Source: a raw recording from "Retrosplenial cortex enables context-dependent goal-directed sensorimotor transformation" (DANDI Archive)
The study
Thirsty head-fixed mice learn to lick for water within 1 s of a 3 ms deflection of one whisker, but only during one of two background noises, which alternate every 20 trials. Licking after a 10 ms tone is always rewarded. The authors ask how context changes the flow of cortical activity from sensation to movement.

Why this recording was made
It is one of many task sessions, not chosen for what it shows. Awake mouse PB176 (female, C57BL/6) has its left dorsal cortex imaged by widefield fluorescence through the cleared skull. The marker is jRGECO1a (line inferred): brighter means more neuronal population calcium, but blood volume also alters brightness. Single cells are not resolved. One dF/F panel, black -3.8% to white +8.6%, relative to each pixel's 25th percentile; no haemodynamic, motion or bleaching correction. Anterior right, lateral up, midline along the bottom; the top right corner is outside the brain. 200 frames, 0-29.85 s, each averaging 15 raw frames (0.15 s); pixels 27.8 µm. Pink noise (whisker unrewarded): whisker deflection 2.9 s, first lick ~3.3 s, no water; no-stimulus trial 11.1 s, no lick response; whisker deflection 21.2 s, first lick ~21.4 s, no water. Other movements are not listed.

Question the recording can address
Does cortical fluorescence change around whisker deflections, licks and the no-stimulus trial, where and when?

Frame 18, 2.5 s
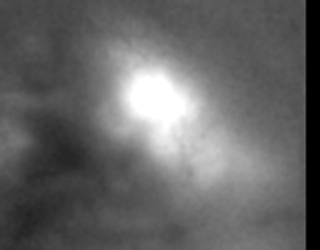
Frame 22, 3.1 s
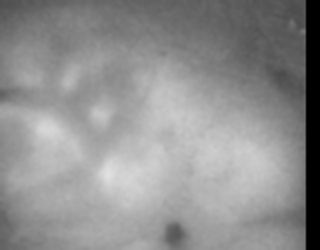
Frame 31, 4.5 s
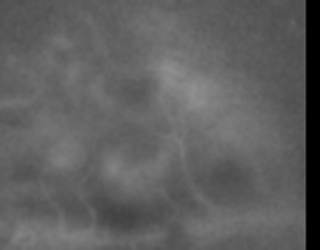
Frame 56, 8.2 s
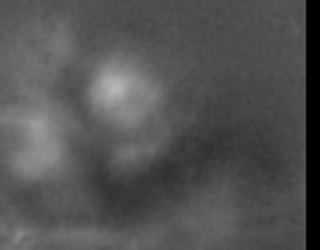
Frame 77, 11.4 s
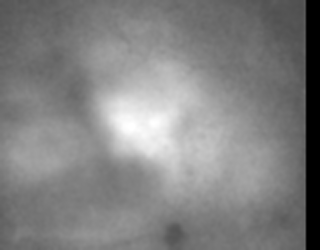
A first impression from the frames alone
Large vessels flip contrast: dark before the first event, bright about 1-2 s after both licks, dark again later. Seen: the curved anteromedial vessel is a faint dark line at 1.7-2.5 s, a bright line at 4.2-5.1 s and again at 22.4-23.6 s, then dark at about 26.4-27.2 s. This weakens note 15's view that vessels simply show when tissue darkens: at 4.2 s they are bright beside active tissue, and in the deep but unclipped parts of the 6.8 and 16.8 s troughs the same vessel is not obvious. Known: oxygenated blood absorbs less than deoxygenated blood at longer visible wavelengths, and draining veins gain oxygen after functional hyperaemia. Inference: this could be a vein becoming more oxygenated after lick-related activity, so the movie may hold a separate slow vascular signal beside the calcium. Calibre change, lateral shift of the vessel by motion, or calcium contrast are alternatives.

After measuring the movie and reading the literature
Surface vessels brighten after two licks, then darken
In one 30-second recording of a mouse brain through the skull, large surface vessels became brighter than the tissue beside them one to two seconds after both licks and darker later; vessels in one mouse with a calcium-blind marker also swung from dark to bright, so this is probably a blood signal rather than nerve-cell activity, although whether licking causes it is not established.

First, what is missing. Cause was not tested: there is no movement trace, second wavelength or focus measure, and this movie has only two licks. A tissue-corrected test of lick-locking in the other movies was not significant (5 of 7 licks up, p = 0.105).

What is seen is solid. Surface vessels carry a slow signal distinct from the patches of cortical calcium. With flanking tissue subtracted, the curved medial frontal vessel goes from -0.24 to +0.44% around the first lick and -0.08 to +0.34% around the second, and is dark again from 24 s. Other vessels follow (r 0.73-0.79), while 22 displaced lines show no mean change. Tissue brightness does not predict it in this clip, and at matched brightness its sign differs between epochs. Sideways motion is an unlikely source. Averaging and smoothing could not create it, but the percentile baseline decides what is called dark or bright.

In 1 of 1 tdTomato movies, vessels also go dark then bright, including about 2 s after its only listed lick. Calcium is thus not required. I infer a haemoglobin signal in draining veins (about 80%). An axial or optical change is the main alternative: a dark spot's small residual correlates with the vessels (r = 0.54), and the late darkening starts in a single 0.15 s frame.

The reader's oxygenation idea has the right sign, but so does a loss of blood. Half-rises come 0.3-0.5 s after licks, yet the second event's strict threshold is crossed only at 0.95 s. I lean slightly towards volume or pressure; it remains untested.

Lick-specificity does not hold. Raw contrast rises after 6 of 7 licks elsewhere (p = 0.012), but tissue brightness explains part, one rise disappears when it is removed, and another movie has a large rise without a listed lick. Nine trials without a lick had raw changes no higher than +0.08, though residuals reached +0.21.

The source paper, in passages searched, does not discuss vessel signals. The nearest paper opened reports an early blood loss from large midline-draining veins during running (PMC11931294); blood-driven fluorescence changes in GFP mice are also known (PMC12119086). What is left is a modest new case: such vessels reversing contrast around two licks in red fluorescence, a caution for reading vessel-rich pixels about a second or more after movement.

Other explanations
1. Venous re-oxygenation (reader). For: 1-2 s delay and right sign; event 2 crosses the strict threshold only 0.95 s after the lick. Against: half-rises 0.3-0.5 s after licks; one-frame drop; the 23.8 s burst is followed by -0.27%, not brightening. About 35%, and not separable from volume.
2. Axial motion, defocus or another field-wide optical change. For: one-frame step in all vessels; dark-spot residual r = 0.54 with vessels; the tdTomato clip shows fast vessel jumps and rim shading near its lick. Against: gradual 1-2 s rises; spot residual small. Not excluded: about 15% as main cause, more likely for the 24 s step.
3. Instantaneous tissue brightness. Against in main: R2 0.00, opposite signs at matched brightness. For elsewhere: R2 0.13-0.55 in the other five movies, and removing it weakens the lick effect to p = 0.105 there. Under 5% in main.
4. Sideways shift. Against: small antisymmetric component. Under 5%.
5. Calcium contrast. Against: tdTomato mouse, though that is a different animal and one clip. Under 5%.
6. Recording gap at frames 160-161. A tissue patch persists across it; raw timestamps not available. Cannot make the gradual rises.
7. Calibre change: widths 7.5-7.9 px bright, 7.5-10.1 px dark, not diagnostic.

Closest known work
Nearest: PMC11931294 (opened, passages read). In awake mice, locomotion causes an early fall in total haemoglobin in large veins draining to the sagittal sinus (mean minimum -2.77%) before a cortical increase peaking about 3 s. Same: probable vessel class, awake behaviour, seconds timescale, expected sign (less blood = brighter). Differs: locomotion, multi-wavelength reflectance, many sessions. Left as new: only that similar vessels reverse contrast around licks in single-wavelength red fluorescence, on 2 licks here and not firmly elsewhere.
PMC12119086 (opened, passages read): GFP fluorescence changes with behaviour through haemodynamic occlusion, from vessel calibre and oxygenation. Differs: mainly two-photon, green.
PMC11177117 (opened, passages read): jRGECO1a widefield with haemoglobin reflectance; no vein reversal in passages read.
PMC4181491 (not opened; abstract): dural vessels constrict during running. PMC8802326 (not opened; abstract): fidgeting drives haemodynamic signals.

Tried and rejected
Automatic ridge detection picked up edges and tissue borders; replaced by hand-seeded traces. Vessel routes were chosen on the variability map, so some selection is built in; displaced lines were the check. Lick specificity rejected: in main, bursts without a listed lick at 7.0, 11.4, 15.9 and 18.9 s gave -0.10 to -0.01 and 23.8 s gave -0.27, but other3 rose +0.78 at 7.2 s with no listed lick, and its 3.3 s lick fell (-0.10 raw, -0.22 residual). In other2 the +0.19 lick rise vanished after tissue correction (-0.02). Width fits undiagnostic. Processing: 15-frame averaging and 0.8 px smoothing cannot create vessel-shaped, seconds-long changes; percentile subtraction sets the zero, hence the sign labels; the 30 s excerpt limits counts. Searches for abdominal-pressure or lick-vein work found no direct match.

